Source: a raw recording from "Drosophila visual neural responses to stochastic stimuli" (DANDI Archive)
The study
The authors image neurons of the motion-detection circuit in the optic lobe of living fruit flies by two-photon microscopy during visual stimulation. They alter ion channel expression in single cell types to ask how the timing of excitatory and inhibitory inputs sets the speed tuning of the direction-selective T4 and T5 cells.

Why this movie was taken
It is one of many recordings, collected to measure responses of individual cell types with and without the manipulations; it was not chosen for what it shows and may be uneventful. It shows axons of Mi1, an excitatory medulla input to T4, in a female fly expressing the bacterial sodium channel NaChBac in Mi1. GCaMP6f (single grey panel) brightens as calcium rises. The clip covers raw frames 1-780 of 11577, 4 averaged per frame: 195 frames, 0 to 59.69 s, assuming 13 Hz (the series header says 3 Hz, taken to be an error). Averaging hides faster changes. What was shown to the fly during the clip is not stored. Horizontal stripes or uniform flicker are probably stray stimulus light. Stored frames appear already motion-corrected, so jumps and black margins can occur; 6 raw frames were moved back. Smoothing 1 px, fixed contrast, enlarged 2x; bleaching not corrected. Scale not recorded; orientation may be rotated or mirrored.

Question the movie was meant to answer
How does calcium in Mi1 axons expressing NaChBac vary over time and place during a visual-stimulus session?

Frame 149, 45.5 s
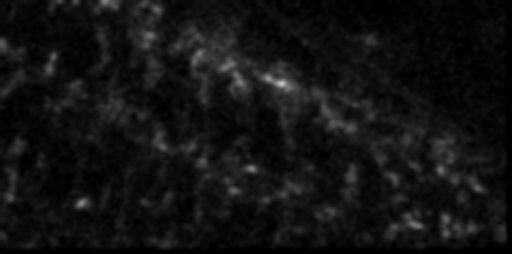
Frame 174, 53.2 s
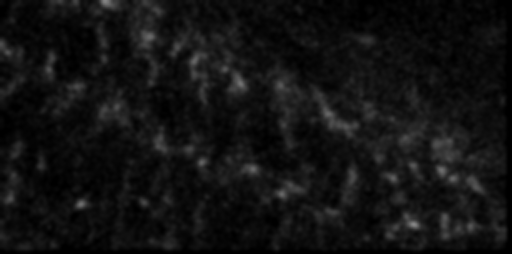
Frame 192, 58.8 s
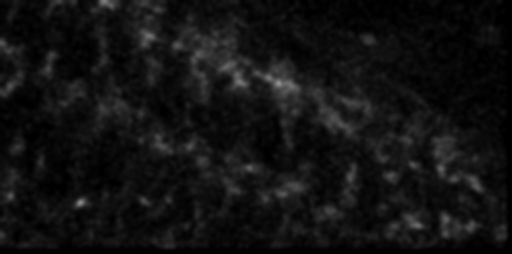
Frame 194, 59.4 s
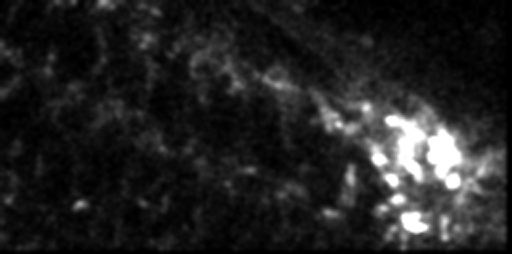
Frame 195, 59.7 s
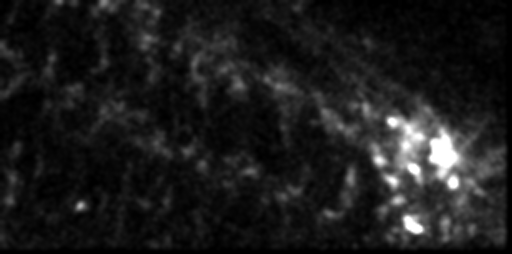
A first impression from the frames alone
The strongest far-end event follows about 18 s of quiet and has no stray-light signature. Seen: the group is dim at 58.8 s, begins rising at 59.1 s, is heavily saturated at 59.4 s and already falling at 59.7 s, without a field-wide lift. It looks at least as large as the first light-linked event and much larger than the later ones. Known: NaChBac inactivates slowly and can support regenerative depolarisation, whereas Mi1 is normally mostly graded. Inference: several neighbouring columns may fire a regenerative burst together after a long recovery, or a stimulus that leaves no stray light may drive them. Recruitment of adjacent columns would need shared input or coupling, because NaChBac in separate cells should not synchronise them by itself.

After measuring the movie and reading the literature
Late flash of fly visual neurons probably stimulus-driven
A bright, seemingly spontaneous burst in motion-pathway neurons at the end of one fly's recording is probably a response to a scheduled visual stimulus, because the one other fly recorded at that point of the session lit up at the same time, about half a second before stray stimulus light appeared.

What could not be tested comes first. The stimulus log is missing, the clip ends before any late stray light could appear, and no control fly covers this session time. The case rests on one event compared between two NaChBac flies.

Mi1 neurons carry ON signals, column by column, to the motion detectors. In this fly the far-end columns flare in the last frames. The flare is seen: 222, 504, 1274 and 918 units in frames 192-195, with a flat dark corner and at most about 2 px of shift. In unclipped pixels it is at least as large at the far end as the first flash, +3.99 against +3.59; in the mid region it is smaller. The preceding quiet is interrupted by a weak event at 53.1-53.7 s that comes with stray light.

Raw-frame numbers put another fly's movie on the same clock; the last flash ends at 30.0-30.3 s in both. The columns rise at 59.27 s here and 59.42 s there, and peak at 59.58 and 59.73 s. In the second fly the background is also at baseline when the neurons rise, and reaches +4 SD at 60.04 s and +11 SD at 60.65 s, after the main clip ends. Stray-light traces before the event match best near zero lag, rank 1 of 182. Three of five events in the second fly sweep across columns, in both directions, as a moving bar or edge would make them do (inference). Neighbours can then light up together without coupling.

Evidence against: one coincidence this tight has a 5.7% chance of arising by accident. The other two main-movie events differ from the second fly's by 1.1-1.4 s; displaced receptive fields could explain that (inference). Activity correlation at zero lag ranks 3 of 183, and an 11.5 s lag fits better. One stray-light corner matches less well, rank 7-13, when one bump is dropped. The 59 s event itself shows no clear sweep.

Averaging four frames limits timing to 0.31 s and hides fast sweeps; clipping hides true size; excerpting produced the apparent absence of stray light. None of these would create a three-frame rise on identifiable arbors.

So stimulus drive, the first reader's second alternative, is probable. The headline alternative, a regenerative burst after long recovery, is not supported, and whether NaChBac enlarges the response is untested. The nearest opened paper, PMC13211874, already shows transient ON calcium responses in Mi1 axons, and PMC6823504 reports stimulus bleed-through when imaging Mi1. Nothing new is established. The source paper could not be opened.

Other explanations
1. Spontaneous NaChBac regenerative burst after long recovery: about 5%. For: NaChBac commonly gives plateau depolarisations (PMC12487611); chance coincidence with one event is not negligible (5.7%). Against: the two-fly timing, the matching stray-light schedule, and the second fly's event after its shortest wait (about 7 s), which peaks at 8.72 against 7.27-9.35 after 10-11.4 s. Going the other way, its area is the smallest (7.26 against 8.13-9.69). Five partly clipped events cannot settle recovery.
2. Stimulus-driven response enlarged by NaChBac or by recovery from flash adaptation: compatible with the best explanation, untested. Flash responses fall from 1187 to 527, then reach 751. No matched control.
3. Coupling or shared input recruiting neighbouring columns: about 2%; not needed if a spatially extended stimulus reaches them. Untested.
4. Artefact of motion, projection, averaging, clipping or display: about 2%. It appears in 3 frames on identifiable arbors with small shifts.

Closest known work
Nearest: PMC13211874 (opened at passages). GCaMP6f in Mi1 axon terminals gives a transient ON response to full-field light decaying to a plateau; receptive fields have a fast ON part. Same: cell, indicator, compartment, general response shape. Differs: no NaChBac; C2 silencing. Left as new: nothing established; only response size under NaChBac to a local stimulus is open.
PMC6823504 (opened at passages): Mi1 imaged at ~13 Hz, graded depolarisation to light increments, stimulus bleed-through subtracted. Differs: voltage and glutamate indicators, full-field noise.
PMC12487611 (opened at passages): NaChBac in Kenyon cells; reviews slow inactivation and plateaus, reports reduced odour-evoked calcium. Differs: cell type; no synchronous multi-cell bursts in the passages read.
PMC5435463 (not opened; abstract): ON-pathway connectome.

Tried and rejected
Clipping, row-wise light, registration and pattern checks found no artefact; the same background measure clearly detects the seven flashes (about 60 to 140 units), so its silence at 59 s means something within the clip. Quiet interval versus size: five partly clipped events, inconclusive. Activity lag scan: not maximal at zero. Chance-coincidence and stray-light sensitivity tests were added: first corner ranks 1-2 of 182 in every variant, second corner 1-13. Neural onset relative to light is not uniform: at 41 s onset precedes the light peak in both flies, but at 53 s in the main movie the light peak (53.12 s) precedes the detected rise (53.73 s). Not possible here: main movie past 59.9 s, stimulus log, darkness, matched controls.

